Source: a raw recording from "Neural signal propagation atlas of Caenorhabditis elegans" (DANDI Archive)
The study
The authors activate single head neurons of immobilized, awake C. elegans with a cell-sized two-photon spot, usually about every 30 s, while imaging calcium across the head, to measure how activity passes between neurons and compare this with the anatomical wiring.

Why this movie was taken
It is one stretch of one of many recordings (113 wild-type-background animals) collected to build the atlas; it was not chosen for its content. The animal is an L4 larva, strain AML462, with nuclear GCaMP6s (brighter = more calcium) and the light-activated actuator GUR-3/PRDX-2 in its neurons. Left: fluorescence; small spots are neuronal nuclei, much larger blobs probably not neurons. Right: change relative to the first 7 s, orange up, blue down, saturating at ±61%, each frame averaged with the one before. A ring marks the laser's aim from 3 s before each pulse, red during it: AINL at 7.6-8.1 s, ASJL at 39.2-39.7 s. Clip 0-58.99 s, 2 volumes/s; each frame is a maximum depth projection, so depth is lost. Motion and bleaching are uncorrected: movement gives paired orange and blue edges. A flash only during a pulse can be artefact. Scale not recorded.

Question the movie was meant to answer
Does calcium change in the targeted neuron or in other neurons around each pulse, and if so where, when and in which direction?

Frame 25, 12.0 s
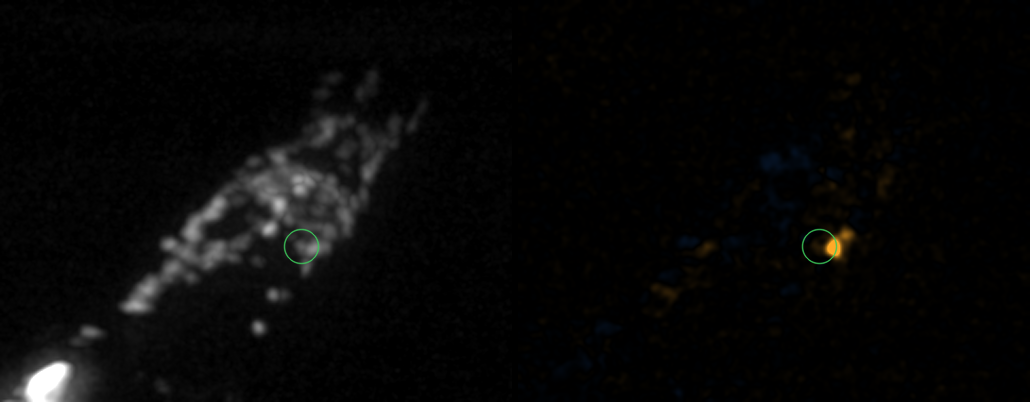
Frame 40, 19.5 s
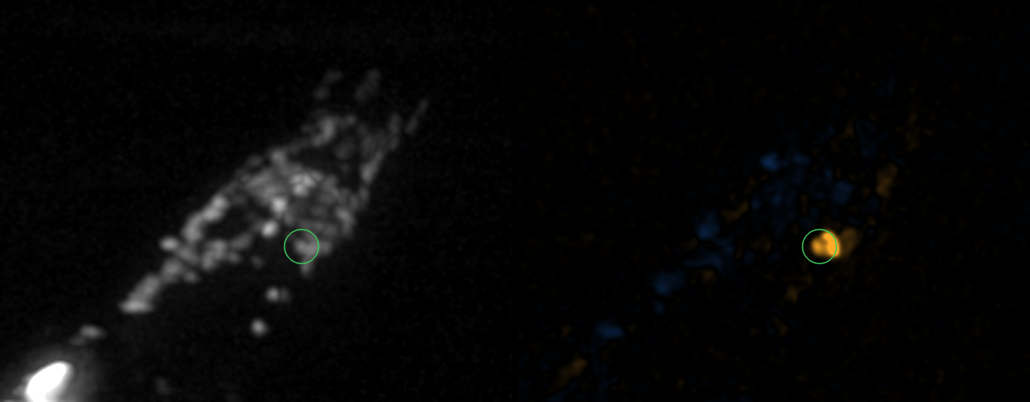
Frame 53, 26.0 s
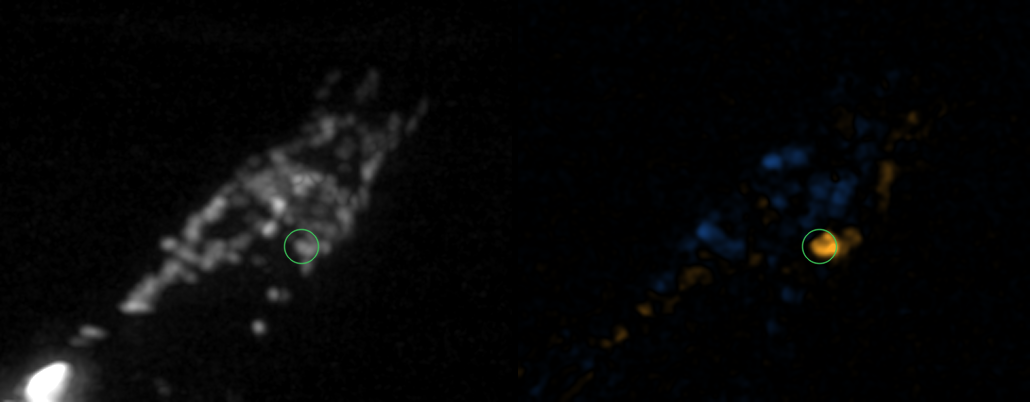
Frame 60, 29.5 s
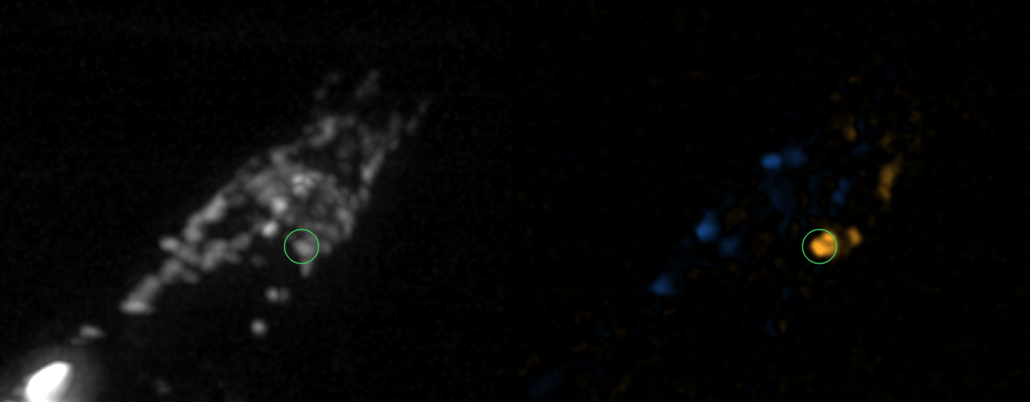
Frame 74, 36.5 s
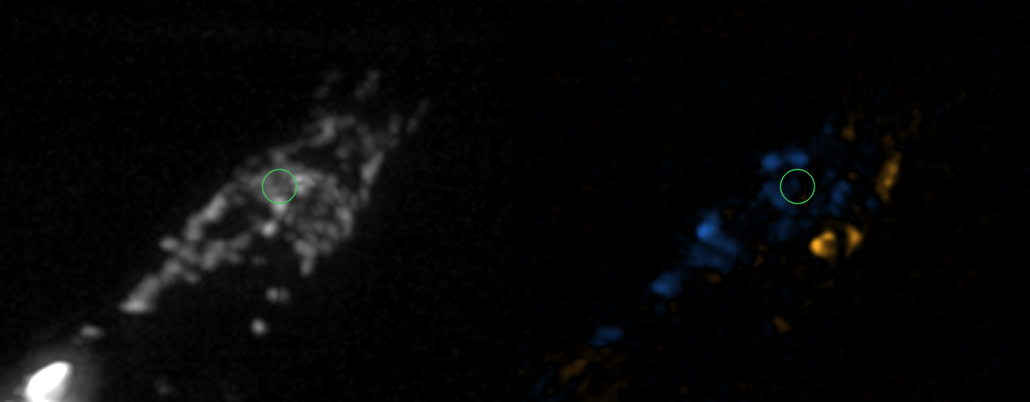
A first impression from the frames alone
AINL pulse is followed by three staggered calcium rises, with the best-centred nucleus rising after its neighbour. Seen: the outer-edge nucleus rises from about 10 s and is saturated in the change map by 11.5-12 s. The part nearer the aim's centre becomes strong only from about 16-19.5 s and peaks near 28-30 s. A spot beyond is distinct by 28.5-29.5 s and strongest around 31-33 s. The neighbours rise while the first is falling. A directly lit cell would be expected to lead, so the order is odd. Inference: the first may be AINL lying off-aim, with followers recruited slowly by peptides, gap junctions or graded synapses. Alternatively all three are directly lit at different effective doses, so each integrates GUR-3/PRDX-2 drive at its own rate.

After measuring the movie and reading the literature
Laser pulse probably lit several neighbouring neurons together
After one laser pulse aimed at one worm neuron, the cell at the aim point and two close neighbours brightened at different speeds; the pulse's own flash was strongest on the two neighbours, so they were probably lit directly, though no test here can rule out a signal passed between the cells.

What cannot be tested here matters most. There is one AINL pulse, in one animal, with depth and cell names lost, and no actuator-free or unc-31 control. Cause is therefore inferred.

The brightenings are real. The outer nucleus (A) more than tripled, with half-rise at 11.0 s and peak at 13.5 s. The nucleus at the ring centre (B) roughly doubled, with half-rise at 17-19 s and peaks at 27-35 s. A spot beyond (E) reached half-rise at 27.5 s. Three of seven maxima near the aim pass the same threshold, against one of 49 elsewhere in the head. The maxima keep their places, and A's step appears in pixels the drawn ring never covers.

Two parts of the description fail. B is slower than A, but not shown to be later. One fit starts B at 7.5 s and A at 9.0 s; across 30 variants B came first in 67 or 87%, with a wide range. And there are more sites: C starts at about 10.75 s, and D, beside E, starts before the pulse. E begins at about 22 s, when head-tip sites also rise, so it need not be evoked.

The pulse leaves a one-frame optical flash. Relative to resting brightness it is 1.14 at A, 1.09 at C and 0.3-0.4 at B, and near zero or negative at H, D and E. I infer that A and C were lit directly along with B, each then following its own GUR-3/PRDX-2 time course: the first reader's second alternative, at about 0.5.

Several results go against this. In five flash pulses with a local responder, flash direction agreed with the earliest responder in two and was opposite in two. The ASJL pulse flashed without a detected nearby responder. About half the offset within the ring disc is expected from uneven brightness. C flashed like A yet started later. A directly lit AINL at the centre, driving A and C, remains possible (0.25), as does AINL being A (0.15).

In the four other movies with known pulses, more than one site rises near the aim in 7 of 8 pulses. Rises are staggered by a second or more in 5 of 8, and in all five the most central riser leads. Local multi-cell responses are thus common in this sample; the AINL order is not repeated.

Projection and smoothing could mix A into B and set cells of different depth side by side, but could not create these rises.

The source paper says most close neighbours stay silent and that response shapes vary. Off-target two-photon activation is a recognised problem. What is left as new is one example, and an ordinary reading suffices.

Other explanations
1. B is AINL, lit directly with a slow response, and A and C are followers (gap junction, synapse or peptide). For: B at ring centre, B's onset may precede A's, A and C delayed 1.4 and 3.1 s, and the most central riser leads in 5 of 5 other staggered pulses. Against: A and C themselves flash most, and A is faster and larger than its supposed driver. Connection between these cells untested. About 0.25.
2. A is AINL, off the drawn aim, and B and C follow (the first reader's first inference). For: strongest flash and first large rise at A. Against: B's onset is not shown to be later, C and B also flash. Identity untested. About 0.15.
3. One nucleus moving in plane or depth. In-plane excluded by fixed maxima, small drift and stable neighbours H and (291,236). A purely axial change cannot be fully tested in a projection, but G (326,246) rose 35 to 46 and back, which could be spill from A, calcium or focus. About 0.05.
4. Spontaneous activity. For A, B and C together about 0.05: such rises are absent elsewhere in the head, though B's raw onset interval reaches before the pulse. For E about 0.6, since head-tip sites also rise from about 21 s; D starts before the pulse.

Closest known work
Nearest: PMC10632145 (opened, passages), the source: same preparation and dataset; argues that most close neighbours stay silent and reports variable response shapes; the passages read do not describe this trial or order.
PMC13014349 (opened, passages): two-photon off-target stimulation, citing responses with the spot about 5-15 um lateral and 20-50 um axial from the soma. Same kind of cause; differs in organism (mouse), opsin and holographic optics.
PMC11228852 (opened, passages): TWISP strain AML462; GUR-3/PRDX-2 mechanism uncertain; rise and fall times said to resemble odour responses. No multi-nucleus sequence in the passages read.
PMC9521893 (opened, passages): PRDX-2 and GUR-3 in H2O2 sensing by I2; no spot stimulation.
PMC7615469 (not opened, abstract only): neuropeptide connectome, background to the relay rival.
Left as new: only one example, in one animal, of likely co-illumination with distinct kinetics per nucleus.

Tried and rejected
Drift or sliding nucleus: rejected. Ring overlay as the source of A: rejected with unmasked pixels. NMF isolated A and a slow centre component but mixed the rest, so fixed Gaussians were used (additive, crude for a maximum projection, rms 6.7 counts). My earlier reading that B's onset clearly fits the pulse was weakened: it depends on template and window. Flash test: positive in 6 of 10 pulses (one weak, z 1.5); AINL offset 3.9 raw px against 0.9-2.3 in the other five, with noise sd 2.1 px in x (about 1.1 raw) when null frames are added. Four pulses show no positive flash, reason untested, perhaps frame alignment. Flash direction as a predictor of the earliest responder failed in general, 2 of 5.
Could processing have made it? Maximum projection cannot create rises this large but can place nuclei of different depth side by side and lets bright A hide early B signal where they overlap; 1 px and 3-plane smoothing spreads A into B. The left panel used for numbers is not frame-averaged; the right panel is, and saturates at A. The excerpt shows one pulse, so the response to a second AINL pulse is unknown. Seven searches gave no report of this sequence.

